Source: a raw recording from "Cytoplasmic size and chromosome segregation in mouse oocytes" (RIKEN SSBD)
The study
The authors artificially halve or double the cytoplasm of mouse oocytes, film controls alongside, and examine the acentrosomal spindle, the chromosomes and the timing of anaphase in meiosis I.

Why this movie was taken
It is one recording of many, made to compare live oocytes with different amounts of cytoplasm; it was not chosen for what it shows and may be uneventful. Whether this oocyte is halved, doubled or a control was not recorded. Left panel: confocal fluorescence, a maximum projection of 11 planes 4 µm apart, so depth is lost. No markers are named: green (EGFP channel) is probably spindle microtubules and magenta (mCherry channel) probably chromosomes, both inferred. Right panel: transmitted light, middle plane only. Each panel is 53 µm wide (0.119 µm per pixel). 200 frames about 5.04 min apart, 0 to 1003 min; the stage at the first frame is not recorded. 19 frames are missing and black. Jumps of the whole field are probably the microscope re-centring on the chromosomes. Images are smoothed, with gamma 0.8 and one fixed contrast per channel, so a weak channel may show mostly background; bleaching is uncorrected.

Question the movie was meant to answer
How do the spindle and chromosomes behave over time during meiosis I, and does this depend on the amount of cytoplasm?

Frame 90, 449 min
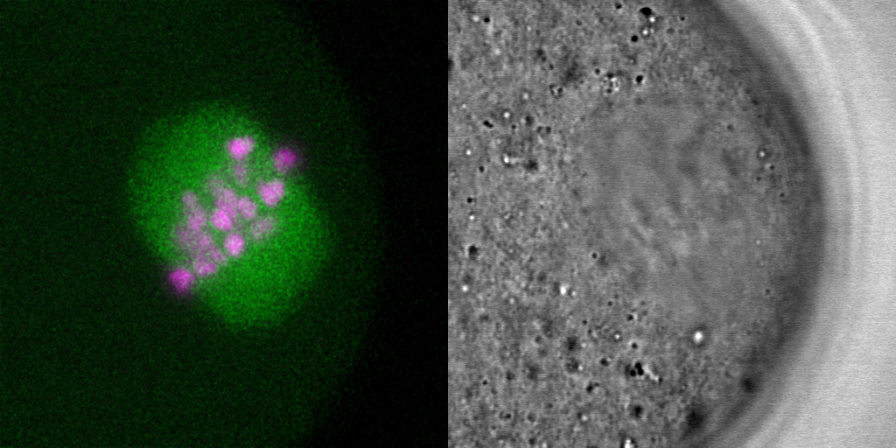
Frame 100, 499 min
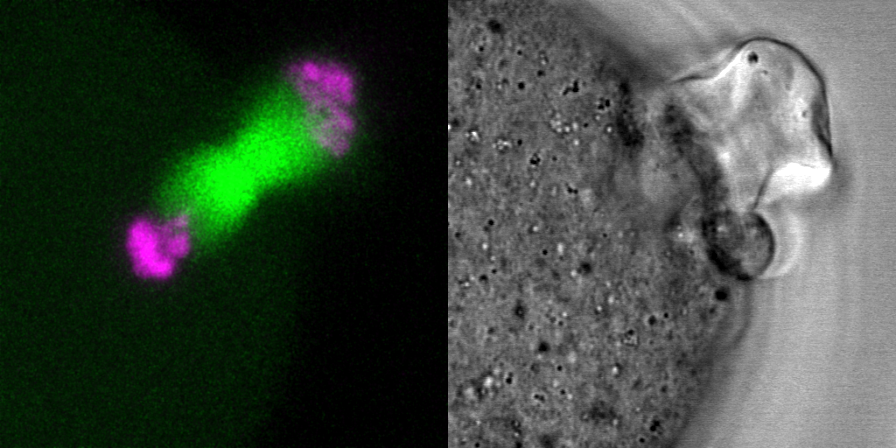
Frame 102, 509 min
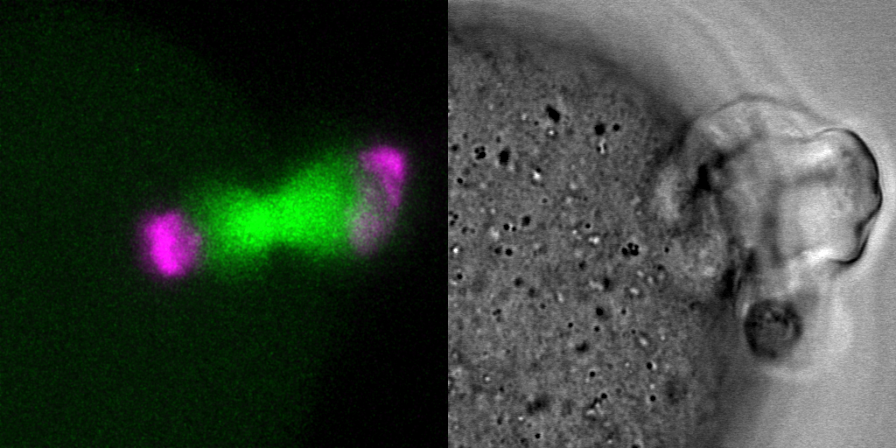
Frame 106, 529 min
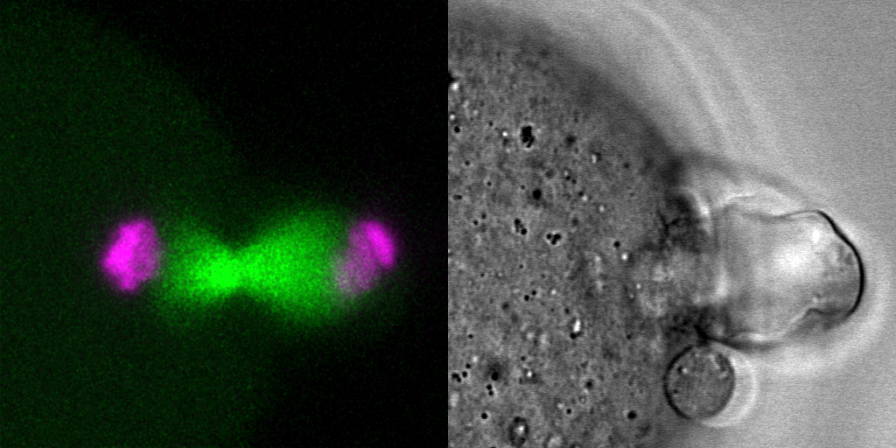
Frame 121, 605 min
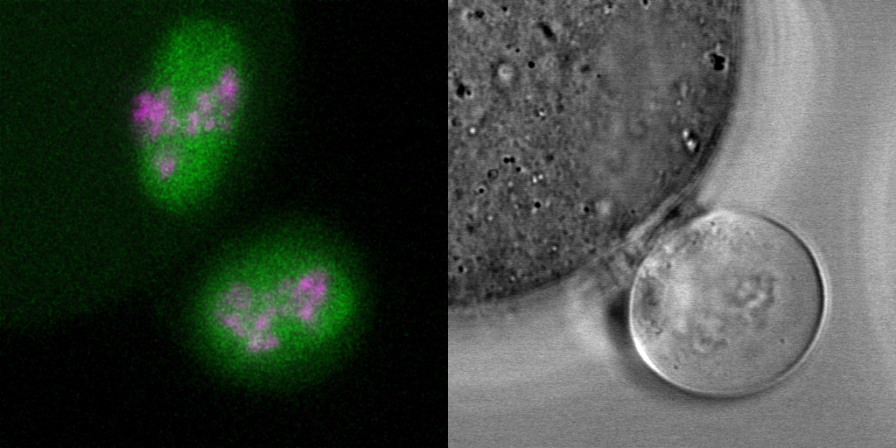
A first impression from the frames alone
Both chromosome sets raise a cortical bulge, then one bulge is abandoned. Seen: at 484 min two bulges with a furrow between them flank the separating sets. By 499 min one set occupies the larger protrusion, the other has moved inward, and the smaller bulge is a sphere without visible chromosomes. Known: chromatin near the cortex can induce an actomyosin cap, and in anaphase II rotation breaks such symmetry. Inference: the outcome looks like a competition decided within about 15 min. The larger bulge at 484 min belongs to the set that was later expelled, so small early differences may decide which set is lost. This could bias which homologs are retained.

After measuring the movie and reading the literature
Two bulges, one chromosome set expelled, first division
In this mouse egg cell, two bulges rose beside the separating chromosome sets at the first division, and as the spindle turned one set went out in the larger bulge while the other bulge was left as a small sphere without visible chromosomes, a sequence already described for the second division; two bulges were seen in 3 of 4 cells looked at, but one clearly beside each set only in this one.

Two tests that the mechanism needs could not be run: actin or myosin imaging with perturbation, and true 3D distances at fast intervals. What follows is what is seen, then what is inferred.

Seen. Anaphase I in this oocyte began with the spindle nearly along the cortex in projection, 7° from the tangent at frame 96. One frame later, at 484 min, the sets were 21 µm apart, and two bulges stood beside them with a sharp furrow facing the midzone. By 499 min the spindle had turned outward; one set sat in the larger bulge and the other lay 18 µm inside the edge. The second bulge became a 9-10 µm sphere without visible chromosomes. It lasted to about 580 min and was not seen to retract. Bulges and sphere are in unprojected transmitted light, so projection did not make them. Projection could exaggerate how parallel the spindle was.

Two protrusions occurred in 3 of 4 oocytes, but a bulge clearly beside each set in only 1 of 4. In L29 and L21 the empty bulge is not over the retained set, and L21 was tilted 37°. L39 mainly made one protrusion.

Inferred. The main movie best fits the published anaphase II sequence: two protrusions, midzone furrow, unstable symmetry, rotation, one protrusion abandoned. One protrusion divided by an off-centre furrow is the main rival and fits the sisters at least as well. Competition between bulges is untested.

Prediction of the expelled set is not established. By projected distance the expelled set was nearer in 3 of 4 oocytes, but in the main movie it was farther (14.9 against 13.4 µm), and the L29 difference is only 1.0 µm. In anaphase II the extruded set tended to be nearer in 76.4% of cases, so even a clear result would repeat a known bias in another division. The larger bulge held the expelled set in 3 of 3, but chromosomes were already inside in two and overlapped it in the main movie. Homologs are unlabelled, so retention bias is not addressed.

Nearest known is PMC8448345, for division II. For division I, PMC6168559 notes that a parallel, rotating spindle is reported by some and disputed by others. What is left is one meiosis I example and a lasting empty sphere. Only the source's record and abstract were readable, and neither mentions this. Cytoplasm class is unknown for all four oocytes.

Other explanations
1. One protrusion divided by an off-centre furrow, its empty part pinched off. For: L29 and L21 show adjacent or overlapping bulges near the outgoing pole, and an empty sphere forms even with a tilted spindle. Against: in the main movie at frame 97 the furrow faces the midzone and each bulge lies beside one set. About 0.25.
2. Generic blebbing of a soft cortex after micromanipulation, possibly without a zona (inferred; not recorded). For: wrinkled, blebby polar bodies. Against: in the anaphase frames viewed the bulges appear only after anaphase onset and only near the spindle. About 0.1, and it could add to either account.
3. Out-of-plane overlap making one protrusion look like two. About 0.05; the furrow at frame 97 and the separate sphere at frames 98-116 argue against it.
All four need 3D or actin imaging to separate fully.

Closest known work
Nearest: PMC8448345 (opened, passages), anaphase II mouse oocytes, n = 70 controls. Two protrusions, one over each cluster, furrow between them, rotation, one set extruded, the protrusion over the internalized set collapses; the extruded cluster tended to be closer to the cortex (76.4%), and the discarded set is said not to be predetermined. Same sequence and same idea; ours is division I, and in ours the empty bulge lasts as a sphere.
PMC6168559 (opened, passages): meiosis I. States that two empty protrusions form in MII, that it is unknown whether protrusion comes first in MI, and that opinions differ, citing reports of a parallel MI spindle rotating 90°. In its own MI oocytes protrusion starts after anaphase onset (20 of 20) and envelops the leading pole. Ours differs in near-parallel start and second bulge.
PMC3179692 (opened, passages): cap protrusion and unilateral midzone furrow rotate the anaphase II spindle.
PMC3690527 (opened, passages): a Cdc42-GTP cap over segregating homologs in anaphase I, two protrusions in anaphase II.
PMC6063951 (opened, passages): homolog bias in MI from bivalent orientation before anaphase.
PMC7341875 (opened): no searched word matched.
Left as new: one MI example (1 of 4 oocytes) with a bulge beside each set, and an empty sphere lasting about 95 min. The MI paper cited inside PMC6168559 was not opened and may show the first part.

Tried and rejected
Early distance to the projected edge as predictor: 3 of 4 for, main movie against, differences of 1.0-1.5 µm in two; not a test. Bulge size as predictor: 3 of 3, but not measured before the set entered or overlapped. K-means on metaphase plates splits the plate and was not used (main 94-95, L29 99, L21 83); L39 frame 83 is doubtful. Axis-to-cortex angle fails at L21 frame 86 and L39 frame 86 (negative centre distance), dropped; L39 frames 77-78 have nearly round spindle outlines (1.08-1.14), so their angles mean little. One bulge per set in sister movies: not upheld. Green in the small sphere (about 20 against 26 in cytoplasm) shows no spindle enrichment, but is a whole-depth projection.

